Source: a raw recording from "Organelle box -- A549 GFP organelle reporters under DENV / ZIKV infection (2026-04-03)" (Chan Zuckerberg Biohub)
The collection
Live A549 human lung adenocarcinoma cells, each well carrying one GFP-tagged organelle marker, were imaged in 3D every 6 h on a spinning-disk confocal, in two uninfected wells, one Dengue-virus well and one Zika-virus well. It pairs organelle reporters with label-free phase across these conditions. For this marker there are 9 Zika, 8 Dengue and 18 uninfected fields; fields of one well may overlap and are not independent replicates.
This movie: one field of the Zika well, D1. Left, GFP-tagged LAMP1, a lysosome marker, as a maximum projection that may not span the full cell depth; it is reduced in size and shown at gamma 0.7 with fixed contrast, so the brightest parts can saturate. Right, label-free phase, one plane, reconstructed from brightfield. Scale 0.352 µm per pixel. Four frames, at 0, 6, 12 and 18 h after the first; filming began a few hours after virus was added, dose not given. No channel reports which cells are infected. Cells can move, divide or detach unseen between frames. Bleaching, drift and focus are not corrected. The field was not chosen for what it shows.

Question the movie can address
What do the LAMP1 signal and the cells' shape, number and position do over 18 h in a Zika-exposed well, and how does this compare with the uninfected and Dengue wells?

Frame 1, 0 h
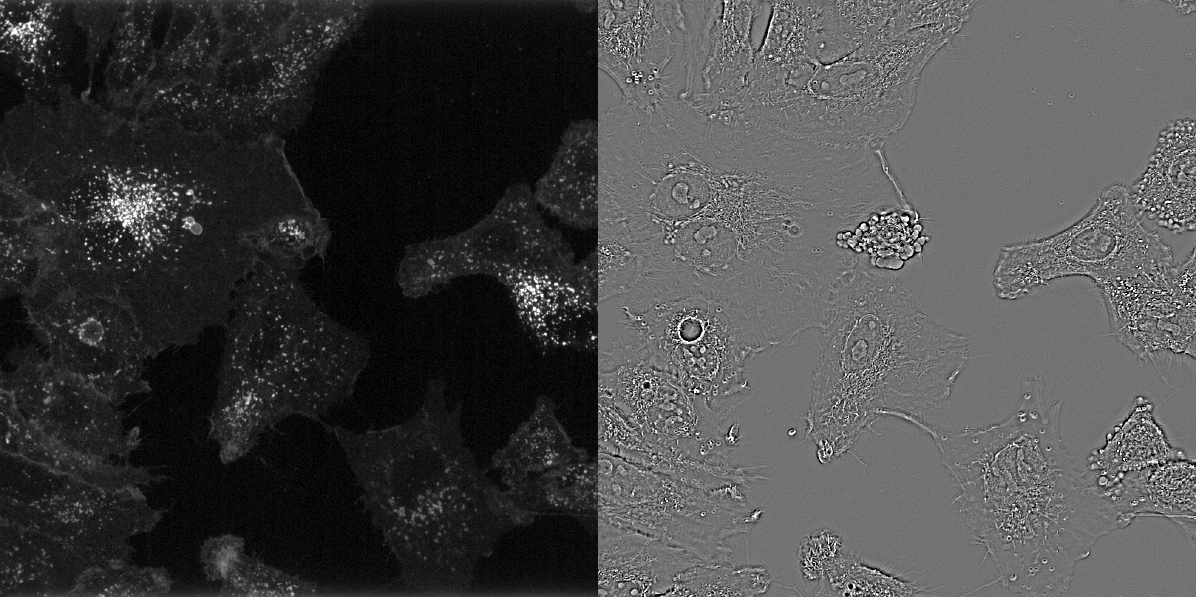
These A549 lung carcinoma cells carry GFP-LAMP1, a heavily glycosylated protein of the late endosome and lysosome membrane. These compartments degrade endocytosed and autophagic cargo, and motors move them along microtubules between the cell centre and the periphery. Zika typically enters by endocytosis, fuses in acidified late endosomes [PMC6500006] and replicates on ER membranes, so the experiment asks whether infection alters lysosome abundance, size or position, or the cells' survival.

At this first time point most cells are flat, attached and spread around open substrate, and LAMP1 resolves into many separate puncta. The cells already differ: one broad cell, apparently with two nuclei, gathers a dense lysosome cluster beside them, while neighbours scatter dimmer puncta through the cytoplasm. Brightness probably mixes reporter expression with lysosome content. Faint LAMP1 also outlines cell edges and thin protrusions, consistent with some reporter at the plasma membrane. In one cell, a LAMP1 ring about 8 µm across matches a large round body in phase, probably a swollen endolysosome or engulfed material.

One cell has contracted into a compact cluster of blebs against the binucleate cell's margin and is probably dying. Three cells at the field's edge, two of them adjoining, also carry small blebs along their borders but keep broad attached bodies and LAMP1 puncta; blebbing of this kind can be reversible, for example as cells respread after division, so it does not by itself mean death. Only hours after virus addition, sporadic death is at least as plausible as Zika damage, and no cell can be called infected.

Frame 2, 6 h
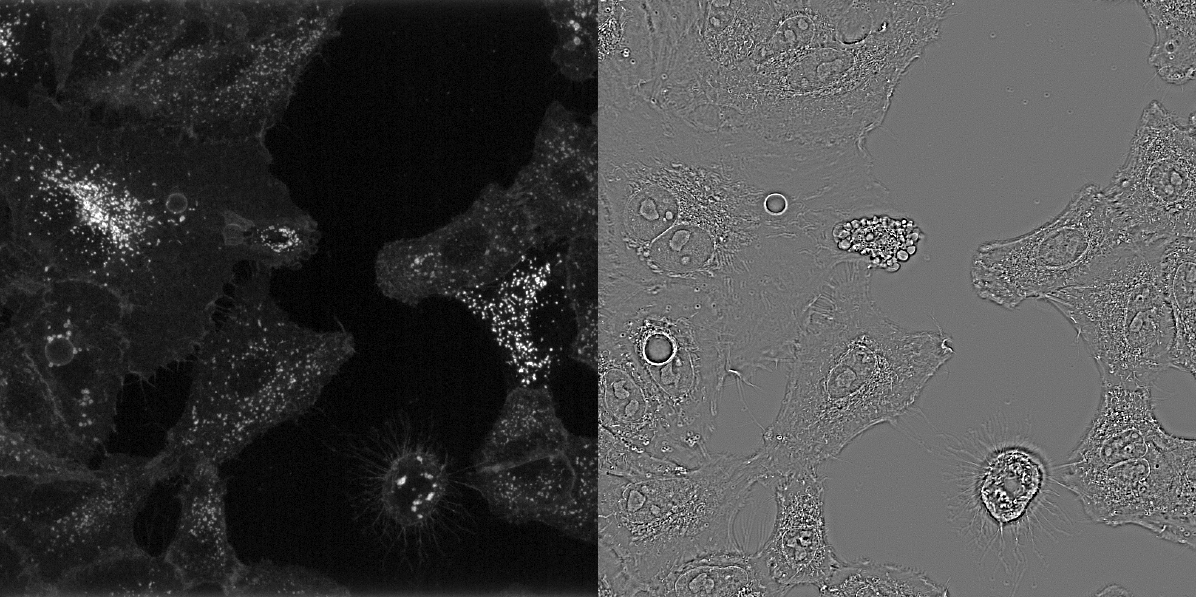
Most cells stay spread and motile, and their lysosomes are redistributed without a common direction, so there is no field-wide LAMP1 response here that could be tied to Zika. The binucleate cell keeps its dense cluster, now elongated beside its nuclei, while a neighbour that held many puncta in a narrow tail now carries them through a broader cytoplasm, probably as it repolarised. The edge cells whose borders were blebbing are now smooth and flat, and the adjoining pair share a straight LAMP1-lined border, so their blebbing was reversible, as in respreading after division, and not a step to death.

The LAMP1-rimmed body has grown from about 8 to 10–11 µm, with bright puncta against its rim, and a similar smooth ring, about 7 µm wide, now lies in the binucleate cell near where smaller paired bodies sat before. Lysosomes probably fuse with these vacuoles and enlarge them, though engulfed material could also explain them.

The flat cell at the open edge has rounded up, leaving radiating retraction fibres and a few coarse LAMP1 clumps around a granule-free centre. Mitotic entry is plausible, but without visible chromosomes early death remains possible. The compact blebbed cell stays in place with discrete LAMP1 puncta, so any death is slow or stalled.

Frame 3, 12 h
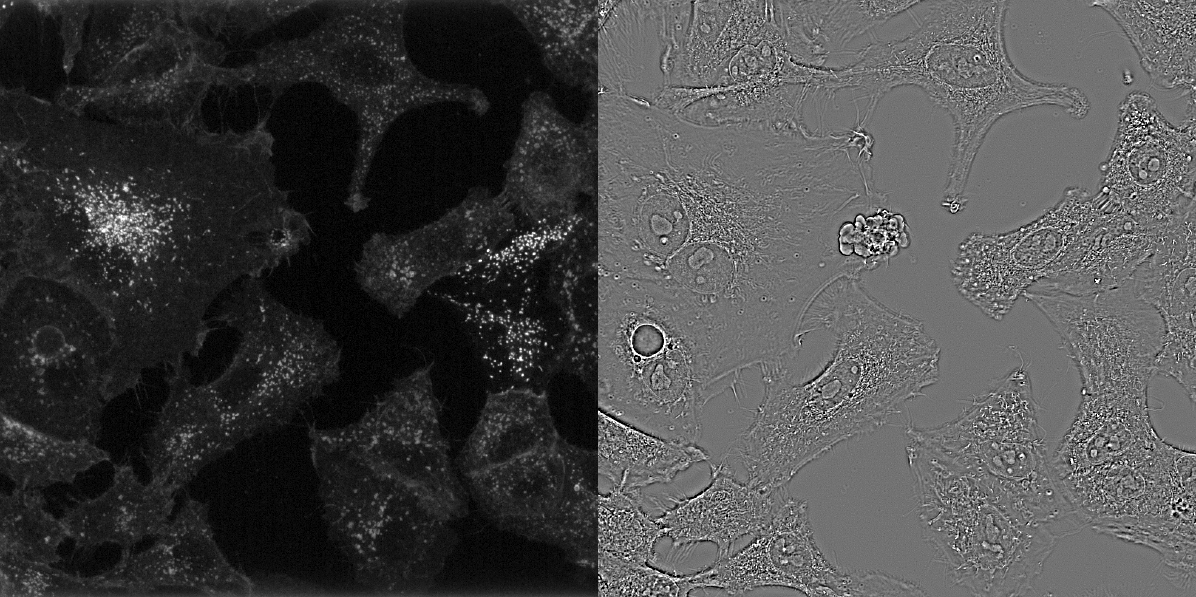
The rounded cell at the open edge most likely completed division: two flattened cells, each with its own nucleus, now lie side by side where it stood, with many small LAMP1 puncta instead of coarse clumps. This weakens the early-death reading, although division itself was not captured and a neighbour could have moved in.

Other cells keep remodelling. One at the upper edge has sent two long, lysosome-containing arms into free space. The brightest puncta beside the open gap, which filled one cell with a single visible nucleus, now form two groups, each over its own granular, organelle-rich zone with smooth cytoplasm between. Nucleoli lie within one group, but no second nucleus or dividing border is clear, so a recent division and a widening single cell both remain possible. A neighbour's lysosomes look coarser near its blunt end, through clustering or swelling, but the field shows no shared shift.

The smooth ring in the binucleate cell is gone, so that vacuole probably shrank, fused or was expelled; the larger LAMP1-rimmed body has widened a little further, to 11–12 µm, with puncta still against its rim. The blebbed remnant is smaller, has coarser blebs and has lost more than half of its bright LAMP1, consistent with continued degeneration. Overall, the other cells remain attached and motile, with no evident Zika-specific damage.

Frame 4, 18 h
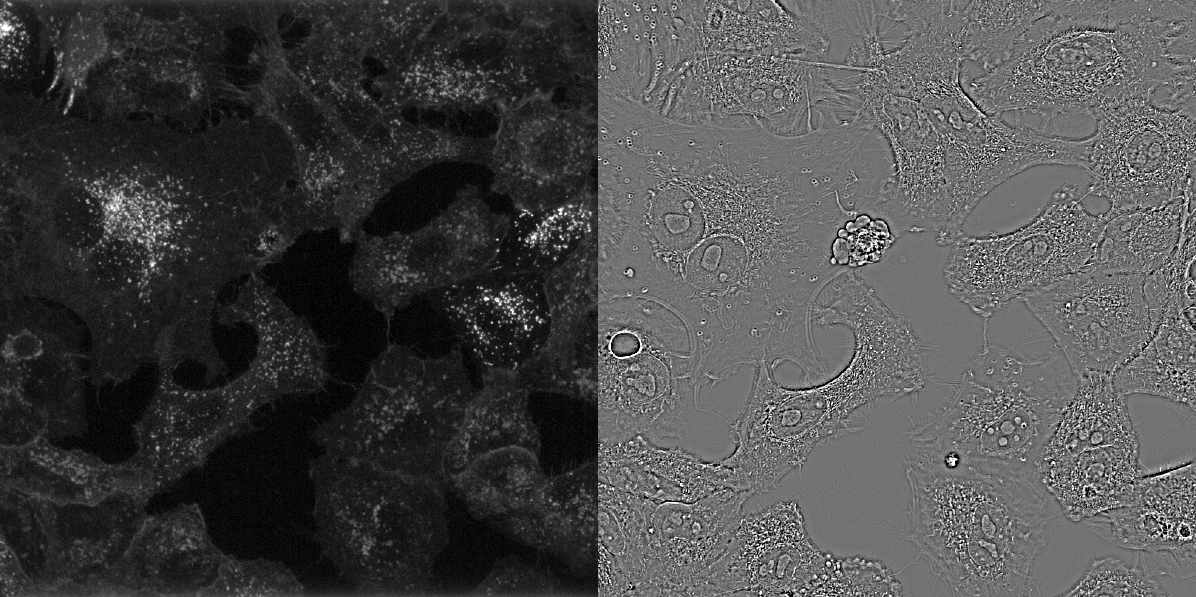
The cells keep moving, spreading and making new contacts, with no wave of rounding or detachment at 18 h; cells now cover about 85% of the field, against about 72% six hours earlier. The two-armed cell's long protrusions have given way to a broad sheet touching neighbours across the former gap. Two nuclei now lie there, so division or an arriving cell may have contributed. The two probable daughters at the open edge have spread further, so their nuclei lie farther apart, but they still touch along a faint LAMP1-lined border, each with its own lysosomes.

The two brightest puncta groups now clearly belong to two adjacent cells with a border between them. Their shared strong puncta and dark cytoplasm suggest sisters, though division was not seen.

The binucleate cell retains its dense cluster. The LAMP1-rimmed body is no longer round, about 11 by 9 µm, with puncta beading its rim; it may be losing volume or simply be squeezed by the cell around it. The blebbed remnant persists, slightly smaller.

Lysosome patterns remain cell-specific, without a field-wide change in position; the brightest puncta are somewhat dimmer than at 0 h, which bleaching or crowding could explain as well as biology. This does not exclude infection; judging a Zika effect requires the uninfected and Dengue fields.

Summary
LAMP1 sits in the membrane of late endosomes and lysosomes, which receive endocytosed and autophagic cargo and are moved along microtubules. Zika typically uses the same acidifying pathway to enter, fusing in late endosomes [PMC6500006]. At 0 h, most A549 cells are spread around open substrate, with LAMP1 in separate puncta whose brightness and arrangement differ from cell to cell. A large binucleate cell keeps a dense cluster beside its nuclei through 18 h, reshaped but never dispersed. Other cells redistribute their puncta as they migrate. Three cells with blebbed borders at 0 h are smooth and flat by 6 h. At 6 h a cell at the open edge is rounded, with retraction fibres and coarse LAMP1 clumps; by 12 h two flat cells with fine puncta occupy its place, probably daughters, and by 18 h they have spread further while still touching. The brightest cell's puncta split into two groups by 12 h and belong to two cells by 18 h. A two-armed cell at 12 h has given way by 18 h to a sheet that partly closes the gap. One compact blebbed cell, probably dying, persists while shrinking and losing LAMP1. A LAMP1-rimmed vacuole grows from about 8 µm at 0 h to 11–12 µm at 12 h, then flattens.

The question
Across all four frames LAMP1 stays punctate and cell-specific. Puncta density over cells is steady (about 36 per 1000 µm²), while the brightest tenth of puncta dim by roughly a quarter. Cell cover rises from about 62% to 85% of the field, through spreading, probable division and perhaps arrivals. Only one cell clearly degenerates, and it was already doing so at 0 h.

Three uninfected fields, from both control wells, behave similarly: cover rises from 58–74% to 75–88%, puncta density falls somewhat, and the brightest puncta dim by about 30–45%. A second Zika field dims by about 35%. Dimming is therefore not a Zika effect and may be bleaching or crowding. In the one Dengue field examined, cover levels off near 75%, bright puncta do not dim, and a few cells are rounded; its several very bright cells affect that measure, rounded cells also occur in an uninfected field, and one field cannot establish a Dengue effect. No Zika-specific change in lysosomes, shape or survival is evident here. Infection is unreported, so cells could be uninfected, early in infection or tolerating it; in another study, low-dose Zika left the confluency of wild-type A549 cultures unaffected for six days [PMC7349056]. With one well per virus, independent wells and an infection marker would be needed.

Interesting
1. One cell holds a LAMP1-rimmed body 8–12 µm across for 18 h, and the binucleate cell shows a smaller ring, about 7 µm, only at 6 h. An uninfected field also shows a LAMP1 ring, about 5 µm across, around a round phase body, so such vacuoles do not need virus. They could be swollen endolysosomes or engulfed material; LAMP1 on the rim is fairly secure, the origin is not. Fluid-phase dextran, an acidity probe and labelled neighbours would separate these, and counts over all fields would show whether virus makes them larger or commoner.

2. LAMP1 is in coarse clumps in the rounded cell at 6 h and in fine puncta in the two cells at 12 h. In U2OS cells, individual lysosomes are larger in mitosis than in interphase [PMC8909281], so lysosomes may swell or cluster during division and recover afterwards, but projecting a thick, round cell could also merge puncta. My confidence is moderate for division, low for clustering. A chromosome marker with 3D imaging every few minutes would test both.

3. The binucleate cell's cluster stays beside its nuclei while the cell edge remodels. A persistent microtubule-organising centre, perhaps after failed cytokinesis, could hold it there. The persistence is clear; the cause is a guess. Centrosome labelling and brief nocodazole treatment would test it.

